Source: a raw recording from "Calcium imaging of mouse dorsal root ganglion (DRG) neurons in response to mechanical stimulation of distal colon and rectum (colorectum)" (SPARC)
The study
The authors image DRG kept ex vivo and still connected to the distal colon and rectum, to characterise how colorectal sensory neurons respond to mechanical and chemical stimuli and where they lie in thoracolumbar and lumbosacral ganglia.

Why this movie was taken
It is one of many routine recordings made across ganglia, mice and stimuli, not chosen for what it shows. It films the T13 DRG of a male mouse (25.8 weeks, zymosan group). VGLUT2 sensory neurons express GCaMP6f (brighter when calcium rises); widefield. The stimulus, inferred from the file name, is probably graded colorectal distension (steps from 15 to 60 mmHg); onset times are not recorded. Only a small share of a ganglion's neurons serve the colon. Top: fluorescence as deposited, reduced in size. Bottom: same field, aligned, each spot's rise over its baseline relative to its surroundings (black none, white 4%), lightly smoothed in space and time; it hides field-wide changes, and movement, focus shifts or debris can light it up. Rings or crescents there during tissue shifts are probably dust. 175 frames, 0 to 34.8 s, one kept in 12, so brief events can be missed. Scale not recorded.

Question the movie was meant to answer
Do any neurons in this ganglion change their calcium signal during the recording, and if so which and when?

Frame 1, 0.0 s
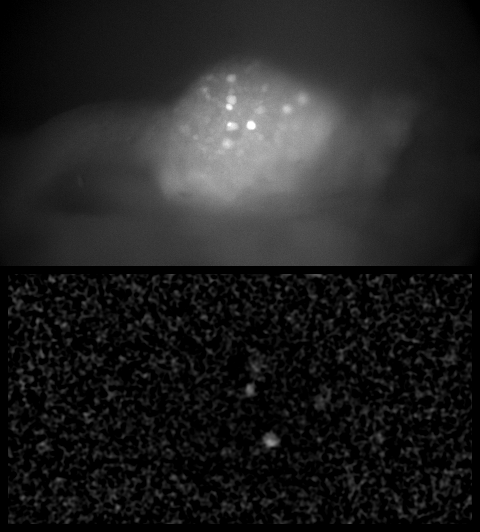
The T13 ganglion holds the cell bodies of spinal sensory neurons whose peripheral axons reach skin, muscle and viscera and whose central axons enter the spinal cord. It appears as a bulging mass with paler nerve or root tissue extending from both sides. Only a minority of its neurons serve the colon. In such cells, distension of the gut wall opens mechanically gated channels in the endings; spikes travel to the ganglion and invade the soma, where voltage-gated calcium channels admit calcium and GCaMP6f brightens. The experiment probably stretches the colorectum in pressure steps to find which somata respond. Zymosan, an inflammatory agent, may have sensitised these afferents, but one animal cannot show that.

At the start, about a dozen somata stand out from a diffuse glow, which is probably out-of-focus neurons and neuropil. Their brightness could reflect high expression, shallow position or raised resting calcium, so it does not by itself mean firing. Two places sit slightly above their own baseline: the brightest soma near the ganglion's centre, and a spot in its lower half where no distinct soma is resolved, perhaps a deeper neuron. Both could be ongoing activity or early bleaching; whether they fall or fluctuate will help decide. No evoked response can be claimed yet.

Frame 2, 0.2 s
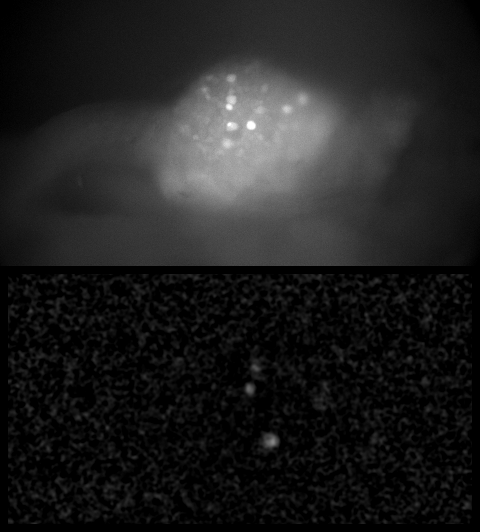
No neuron visibly begins a new calcium response over this fifth of a second. The brightest central soma and the patch in the lower half of the ganglion stay slightly above their own baselines, and a fainter elevation just above the central soma, already hinted at before, is a little clearer against weaker background flicker. Because all three stay in place, random pixel noise is an unlikely cause, though temporal smoothing also links neighbouring frames.

The lower patch is compact and about the size of a soma, which fits a neuron lying below the focal plane, its light blurred by the tissue above. In DRG somata GCaMP6f usually takes 1 to 2 s to return to baseline after a spike (PMC6513768), so a steady signal over this interval could mean continued firing, calcium still being cleared from an earlier burst, or a slow drift such as bleaching. The other bright somata show no clear rise, so their brightness still says nothing about firing.

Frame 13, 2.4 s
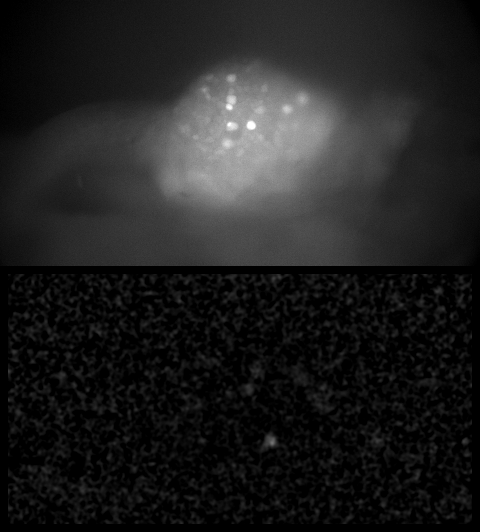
No neuron starts a clear response here. Instead, the early signals are falling. The brightest central soma loses about half of its small elevation by about 1 s and then stays weak, while the fainter spot above it has also dimmed. The patch in the lower half of the ganglion declines more slowly, by about a third, and has become smaller, but it remains the strongest signal.

This weakens the idea of sustained firing in the central soma. Calcium left from activity before the recording may be being pumped out or buffered, which can take seconds in a large cell body. Early bleaching or a slight focus change could also produce the fall. Uniform bleaching would largely cancel against the surroundings, so the different rates hint at cell-specific causes without proving them. A faint, diffuse elevation on the side of the ganglion beyond the central soma is too close to noise to call a response.

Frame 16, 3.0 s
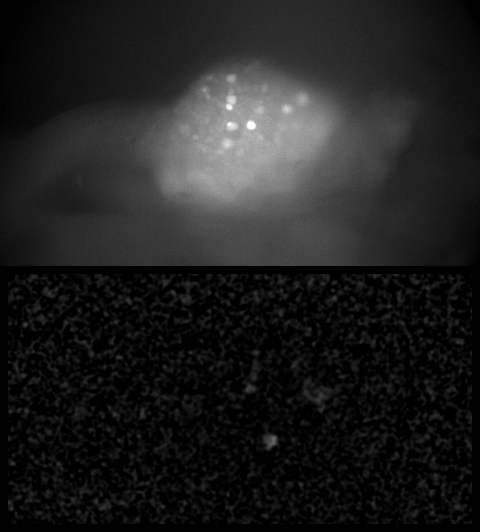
No neuron starts a clear calcium response in this interval. The lower patch stops declining and holds roughly steady, so the simple picture of leftover calcium being cleared now fits less well. Low-rate firing in a deep neuron could sustain it, but so could a small focus offset.

The faint elevation on the ganglion's flank beyond the central soma persists and gathers into a somewhat more compact patch. That makes pure noise less likely than I suggested earlier. It is still very weak, broader than a single resolved soma and has no distinct cell body within it. It may be blurred light from one or more deep neurons, or a slight tissue shift.

The weak central signal extends as a thin streak away from the lower patch, a shape unlike a single soma. It also lies near the margin of the brightest soma rather than squarely on it, so my earlier assignment to that cell is uncertain. The bright somata show no convincing rise.

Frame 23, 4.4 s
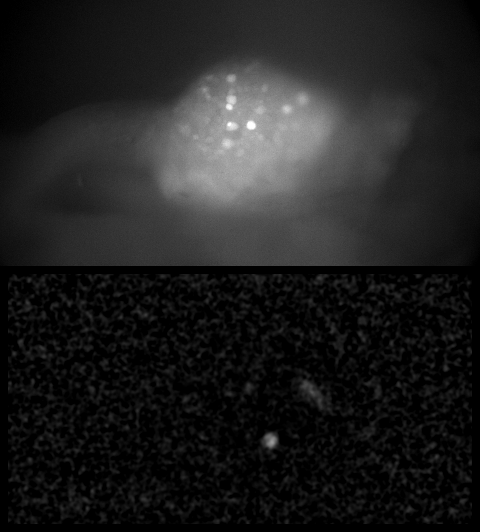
The neuron probably lying beneath the lower patch appears to take up calcium again. Its signal stays weak until about 3.6 s, is clearly stronger by 4.0 s, and by 4.4 s has gained roughly 1% over its surroundings as a round, soma-sized spot. Bleaching or clearance of old calcium cannot explain a renewed rise, and the ganglion holds its position while it happens, so a fresh burst of spikes, opening voltage-gated calcium channels, is now the better explanation. The rise is small, as expected if out-of-focus tissue glow dilutes a deep cell's signal. Colonic pressure could drive it, but so could spontaneous firing.

The flank elevation also strengthens, starting slightly earlier, mostly at the end nearer the ganglion's centre. It narrows into an oblique band longer than any resolved soma, so blurred neighbouring neurons or an axon bundle are more likely than one cell body. Because the tissue is still, sideways movement explains it poorly, although a focus drift is not excluded. The central streak has nearly faded, and the bright somata show no clear response.

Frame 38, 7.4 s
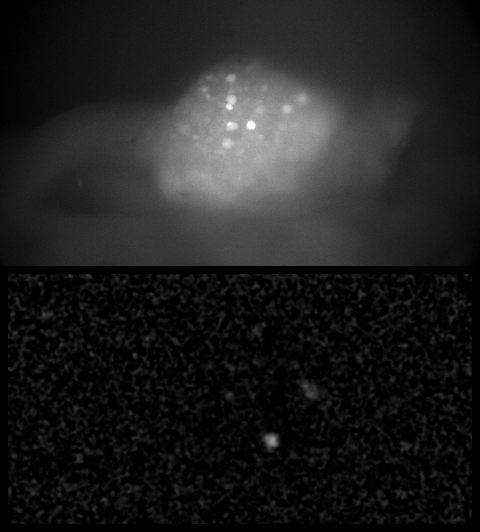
The deep neuron presumed to lie under the lower patch holds its raised calcium signal for about 3 s, climbing slightly to a broad peak near 6.5 s. One short burst would normally fade within 1 to 2 s in a DRG soma (PMC6513768), so a real response would need repeated spiking or slow calcium clearance. The ganglion jerks sideways and back between about 5.2 and 6.8 s, by a few percent of a soma's width. The patch's signal barely changes with these jerks, which argues against tissue sliding past dust, though no soma is resolved there. The rise also began before the first jerk, so nothing here ties it to a mechanical stimulus.

The flank signal contracts toward the end nearer the ganglion's centre, which brightens into a roughly soma-sized spot by about 6.4 s, then weakens. This makes a single blurred neuron there more plausible than before. A faint rise of well under 1% appears at another bright soma, farther up the ganglion, at about 5.4 to 6.6 s. It coincides with the jerks, and its steep brightness edge makes it sensitive to them, so it is not a convincing response.

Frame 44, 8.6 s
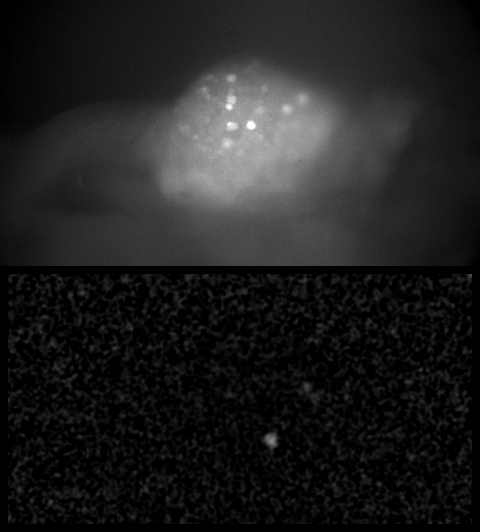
No neuron begins a new calcium response in this interval, and the existing signals ease slightly. The deep neuron presumed to lie under the lower patch keeps most of its elevation but looks a little dimmer by 8.6 s. If the signal is calcium, entry no longer quite matches removal by pumps and buffering, as might happen if firing slows through adaptation. The drop is small enough that bleaching or a slight focus drift could also explain it. A signal lasting more than 4 s with so little decay still needs repeated spiking, unusually slow clearance or a non-neuronal cause.

The flank signal fades further and ends as a faint spot with a weak tail, close to background. It does not settle into a stable soma outline, so the single-neuron reading I favoured more at 7.4 s loses support. The trace at the bright soma beside the brightest one also sinks into the flicker, so it was probably noise.

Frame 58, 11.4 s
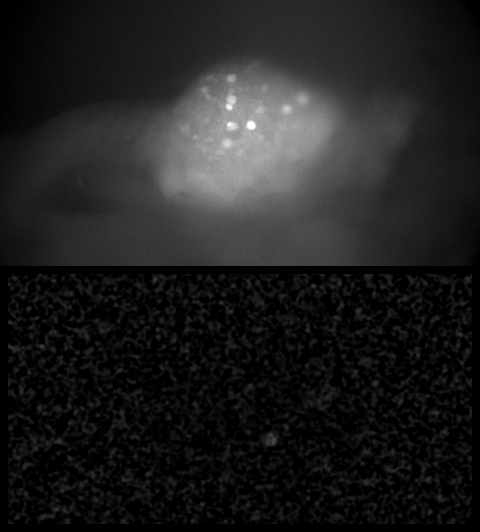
The deep neuron presumed to lie under the lower patch now seems to be losing calcium. Its signal stays close to its earlier level until about 9.6 s, eases through 10.4 s, and by 11.4 s is a dim spot at roughly half its former strength, still in the same place. If this is calcium, spiking has probably slowed or stopped, so pumps and buffers now remove calcium faster than it enters. GCaMP6f in DRG somata usually returns to baseline 1 to 2 s after a spike (PMC6513768), so a signal only half gone after nearly 2 s suggests a gradual fall in firing or slow clearance from the soma. Adaptation or falling gut pressure could cause that. The ganglion hardly moves during the decline, so tissue drifting back past a dust spot is a poor explanation.

The flank signal disappears into the flicker by about 10 s, then a very faint, diffuse haze returns near the same place by 11.4 s. It has no soma outline, so it still does not count as a neuronal response. The bright superficial somata show no clear change.

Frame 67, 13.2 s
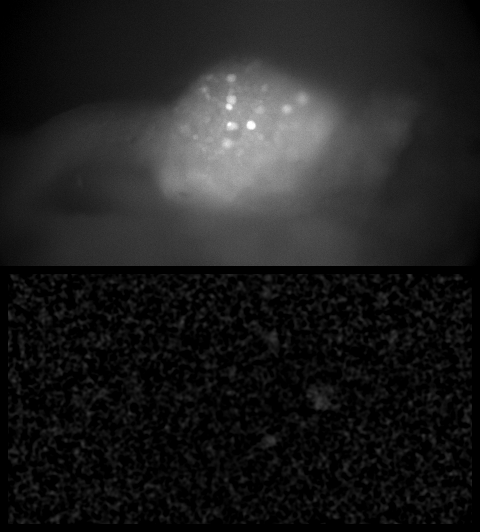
The deep neuron presumed to lie under the lower patch loses nearly all its signal and is barely above the flicker by about 12.5 s. If this is calcium, clearance is nearly complete about 8 s after the renewed rise. What remains at 13.2 s is a weak, oblique trace, too faint to call a new rise.

A small signal also appears near the ganglion's upper margin from about 13.0 s, where no bright soma sits. Its outline is ragged but it is centred on one soma-sized spot. It could be a first, weak calcium entry of well under 1% in a dim or slightly deep neuron. The ganglion begins a slight sideways shift at almost the same moment, and this edge of the tissue is sensitive to movement, so the two cannot yet be told apart: a shift that lasts should leave a lasting signal, whereas calcium should clear.

The flank haze gathers by about 12 s into a compact but ragged patch and stays to 13.2 s while the lower patch fades. A deep neuron, or several blurred together, could be taking up calcium there. However, the patch is broader than the sharp somata and its outline has changed repeatedly, so it stays uncertain. The bright superficial somata still show no convincing rise.

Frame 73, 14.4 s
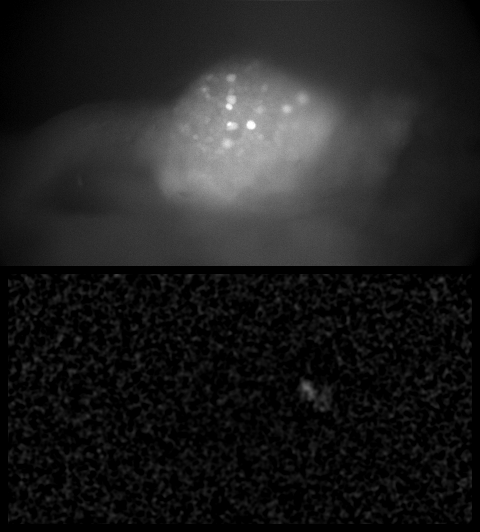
A deep neuron on the flank, on the side nearer the ganglion's centre, may now be taking up calcium. The flank patch first stretches obliquely, then from about 13.8 s its inner end brightens steadily into a compact, roughly soma-sized spot by 14.4 s, while the outer part stays dim. Unequal change in adjoining parts would fit two neighbouring cells, one of them firing more, with spikes admitting calcium faster than pumps remove it. A rise over about half a second is plausible for a spike train read through GCaMP6f, though temporal smoothing blurs its onset. No sharp soma is visible there, so this remains a candidate response.

The ganglion completes a slight sideways shift by about 13.4 s and keeps its new position, perhaps tugged through its nerve as the colon is stretched. The flank's inner end keeps climbing for a second after the movement is over, so the shift alone explains it poorly. The weak signal near the upper margin fades by about 14.0 s although the tissue does not return, which fits a small, brief calcium entry in a neuron there better than movement. The lower patch sinks into the flicker too, ending its slow decline. The bright superficial somata show no clear response.

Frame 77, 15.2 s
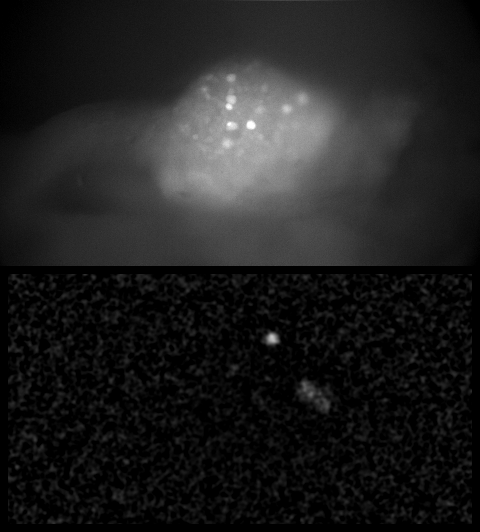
A neuron near the ganglion's upper margin probably begins to fire here, the most convincing candidate response so far. Nothing rises above the flicker there at 14.8 s; by 15.0 s a compact, round, soma-sized signal appears, and by 15.2 s it is about twice as strong and still in place. It sits exactly where a weak signal came and went at about 13.0 to 13.8 s, so that was probably a smaller calcium entry in the same cell. Such a fast, confined rise fits a spike burst opening voltage-gated calcium channels in one soma, with GCaMP6f reporting the entry. No bright soma sits there, so the cell may rest dim or lie slightly deep. The ganglion does not move as the signal rises and no matching signals appear along its other edges, which argues against a tissue shift, though drifting debris remains possible. Whether it decays like a calcium transient will be a useful test. The ganglion moved to a new position at about 13.4 s and is still held there; if that movement marks a distension step, the cell fires about 1.6 s after its onset. Spontaneous firing would look the same.

The flank patch does not jump with it. Its outer part slowly catches up with its inner part, forming one oblique band, which weakens my suggestion of a single inner neuron firing.

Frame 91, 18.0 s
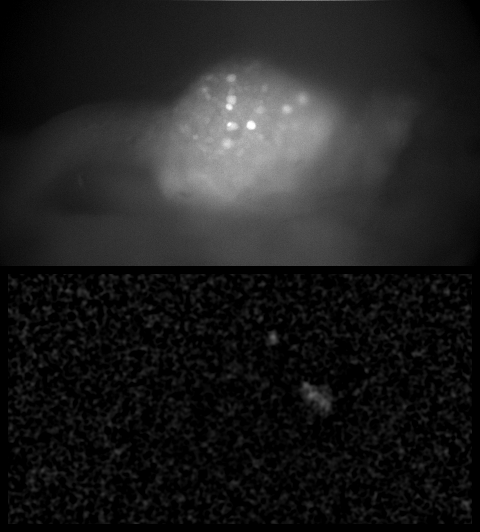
The neuron near the ganglion's upper margin shows the rise, hold and main fall of a calcium transient. Its signal reaches its height by about 15.6 s, at roughly 5% over its surroundings, holds as a round, soma-sized spot until about 16.8 s, then falls from 17.0 s to about a third of its peak by 18.0 s. This largely passes the decay test I set and strengthens the case for real firing. The hold of more than a second probably reflects a spike train rather than a single spike, with calcium entry keeping pace with removal until firing slowed and pumps and buffers prevailed.

The ganglion, displaced since about 13.4 s, springs back at 18.0 s. A hold of nearly 5 s matches the 5 s distension steps used in similar colorectum-DRG preparations (PMC6513768), so it probably marks one pressure step transmitted mechanically through the nerve. If so, the cell began its main firing after the step had started and was already losing calcium about 1 s before the release. A rapidly adapting stretch afferent could do this, but so could a spontaneous bout that happened to fall within the step.

The flank band barely changes meanwhile, so it follows a separate course, perhaps slow deep activity. One bright superficial soma flickers faintly, still too near noise to count.

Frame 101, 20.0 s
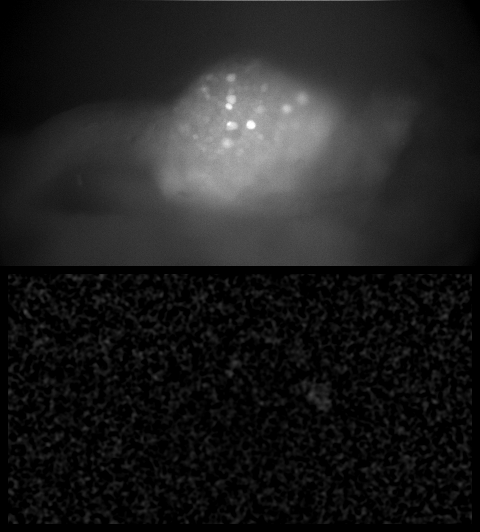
The neuron near the ganglion's upper margin keeps clearing calcium, but with a slow tail: after its steep fall a weak trace lingers, with a slight hump near 19.2 s, and about a tenth of its peak is still there at 20.0 s. Fast buffering and pumping probably removed most of the calcium, leaving a slower phase such as release back from mitochondria, or a few late spikes. With no strong new rise, its firing looks like one main bout of a few seconds.

The ganglion shifts sideways again at 19.6 s, in the same direction as before and farther, and stays there, as a second and stronger distension step would make it do. Neither the upper-margin cell nor any other neuron clearly begins to fire with it, which argues against that cell simply following pressure.

The flank signal now weakens too, but slowly. Its oblique band holds until about 18.8 s, then dims to a small, faint, ragged patch by 20.0 s, mostly at the outer end. The fall starts before the shift, so it could be slow calcium clearance in deep, blurred neurons, but still no soma outline emerges.

At 20.0 s a faint trace appears about where two bright superficial somata lie. It follows the shift and is barely above noise, so movement is its likeliest cause.

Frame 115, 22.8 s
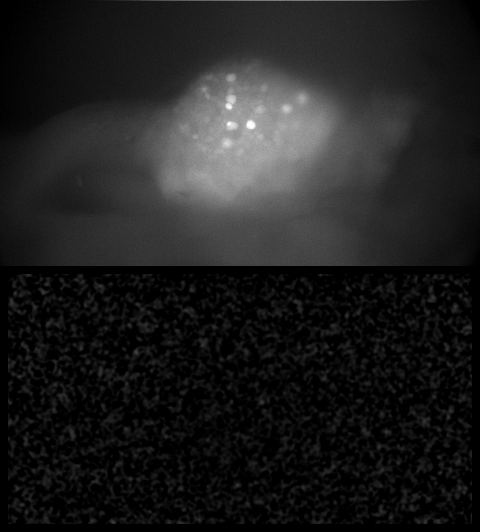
The ganglion falls quiet: for the first time in this recording, no spot stands above the flicker, so no neuron shows detectable calcium entry. The neuron near the upper margin loses the last of its slow calcium tail by about 21.5 s. The flank signal thins to a faint oblique remnant by 21.0 s, is barely traceable at 21.4 s and is lost by 21.8 s. It has therefore lasted about 10 s since its haze returned and faded over some 3 s, more slowly than the main fall of the upper-margin cell. If neuronal, this would fit firing tapering off in deep cells, with slow clearance from large somata. The ganglion holds its displaced position throughout, so tissue drifting back is not the cause, though a slow focus drift could be.

The trace over the two bright superficial somata is gone by 20.4 s, so it was probably a passing effect of the shift. Those cells stay bright without rising, as expected if their brightness reflects expression or depth. The held displacement suggests that the colon is still distended. If so, the afferents visible here are insensitive to this pressure, already adapted, or firing too weakly or too deep to be seen.

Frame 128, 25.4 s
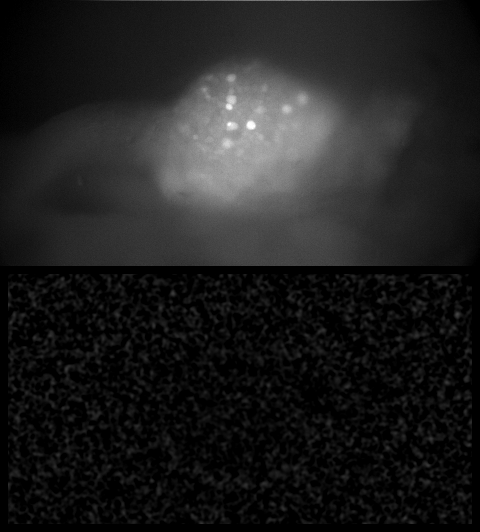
The ganglion stays quiet: no neuron shows a detectable rise in calcium from 22.8 to 25.4 s, and neither the cell near the upper margin nor the sites of the lower and flank patches light up again. At 24.4 s the ganglion springs back, ending a displaced hold of about 4.8 s. This second hold of nearly 5 s, larger than the one from 13.4 to 18.0 s, fits graded distension steps, and no visible neuron fired during it or at its release. A faint haze at 24.8 to 25.0 s lies outside the ganglion, away from its cell bodies; it follows the release and is gone by 25.4 s, so it is not a neuronal response.

The upper-margin neuron has been silent for about 4 s since its calcium cleared. A stretch afferent excited by the smaller step should normally answer the larger one, so its earlier bout now looks less like a simple pressure response and more like spontaneous or irregular firing, although adaptation is possible. From about 23 s the flank area that was raised earlier slips below its own baseline. The tissue was held still when this began, so it looks like a slow decline and not a shift. The bright superficial somata remain bright without rising.

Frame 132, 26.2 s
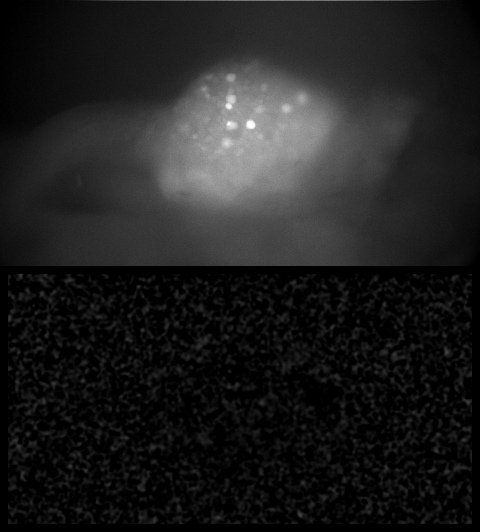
The ganglion is displaced again, abruptly and farther than before, at 26.0 s, which probably marks the next and strongest distension step so far. No neuron shows a convincing rise in calcium with it by 26.2 s, and the cell near the upper margin stays silent, about 5 s after its transient cleared. At the same moment a very faint, diffuse haze gathers close to the two bright somata on the flank. It is barely above the flicker, has no soma outline and accompanies the movement, so it is not yet a response.

Deeper on the same flank, the area already below its baseline becomes more evenly dark. Its decline began about 3 s ago while the tissue was still, so the new shift can at most have deepened it. Deep neurons now quieter than when their baseline was set, a slow focus drift or uneven bleaching all remain possible. If the haze sharpens into one soma, firing would become more plausible.

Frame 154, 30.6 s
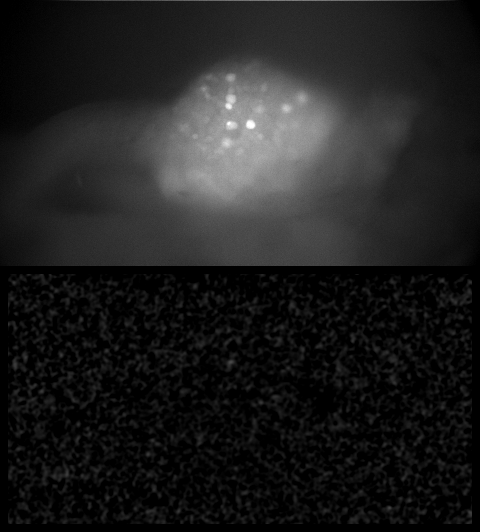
The ganglion stays quiet: no neuron shows a convincing calcium rise from 26.2 to 30.6 s, and the cell near the upper margin has been silent for nearly 10 s since its transient cleared. The ganglion remains at its largest displacement all this time. If this is the highest pressure step, then no afferent visible at this depth encodes it, and the upper-margin cell did not behave as a stretch receptor whose firing grows with pressure. Colonic neurons are a minority here and could lie outside the focal layer. The haze beside the two bright flank somata fades into the flicker instead of sharpening into a cell, so it was probably not firing.

The flank area that dropped below its baseline stays low throughout. Such a lasting drop is unlikely to be random noise. Deep neurons there could have settled to lower calcium after earlier activity, but a slow focus drift or uneven bleaching fits equally well, and no soma outline favours the first.

At 30.6 s a faint, small trace lies about where one of the bright superficial somata sits. It could be the start of calcium entry, but similar traces have vanished before, so it must strengthen in place to count as a response.

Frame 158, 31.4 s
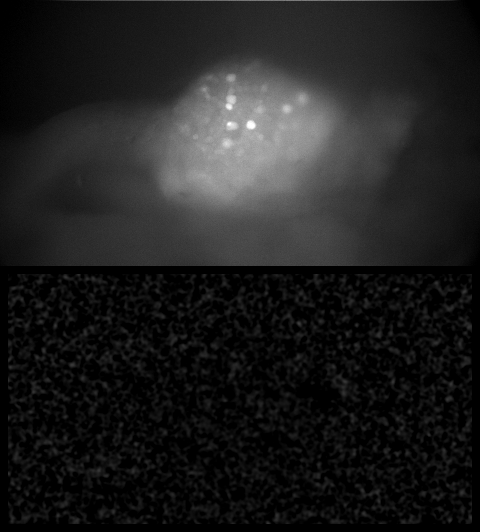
The ganglion springs back at 31.0 s after about 5 s at its largest displacement, so what was probably the strongest distension step ends with no visible calcium response, either during the stretch or at its release. The cell near the upper margin has been silent for about 10 s since its transient cleared. The faint trace at one bright superficial soma lingers at 30.8 s but is lost as the tissue moves, without strengthening. It fails the test I set, so it was probably noise or an effect of the held position, although a very small calcium entry close to the flicker cannot be excluded.

The flank area below its baseline remains low and stands out most clearly around 31.0 to 31.2 s. It does not recover when the ganglion returns, so the sideways displacement was not what kept it low; deep cells resting at lower calcium, slow focus drift or uneven bleaching remain. At 31.4 s a weak, diffuse haze lies just beyond it, at the ganglion's outer margin. Coming right after the movement and without a soma outline, it is not counted as firing.

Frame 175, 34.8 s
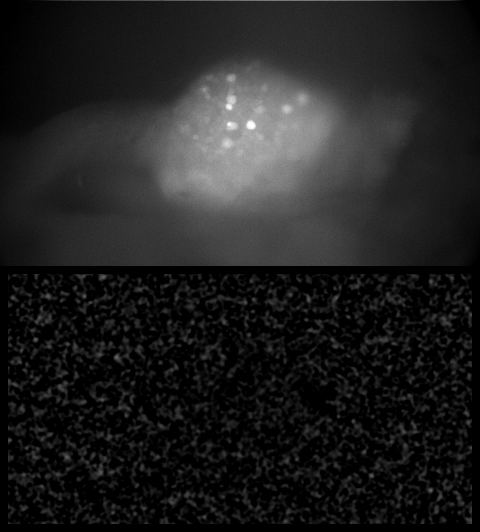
The ganglion ends the recording quiet, with no neuron showing a convincing rise in calcium between 31.4 and 34.8 s. The cell near the upper margin has been silent for about 13 s since its transient cleared. The haze at the outer margin fades by about 32 s, while the flank area beside it stays below its baseline to the end although the ganglion is no longer displaced; slow focus drift, uneven bleaching or deep cells resting at lower calcium remain possible. Two small, faint spots near 33.8 s fade without strengthening. The stronger flicker at 34.8 s also covers areas without cell bodies, so it is probably less smoothing at the recording's end, not firing.

Overall, one neuron near the upper margin probably fired a weak first event at about 13.0 to 13.8 s and a main bout from 15.0 s, with a tail to about 21 s. The lower patch, raised at the start and again from about 4 to 12 s, is a weaker candidate, and the flank patch weaker still. The ganglion's displacements probably mark pressure steps at about 13.4, 19.6 and 26.0 s, after a smaller, unclear one near 6.7 s. No signal recurs with the steps, so none can be called a pressure response.

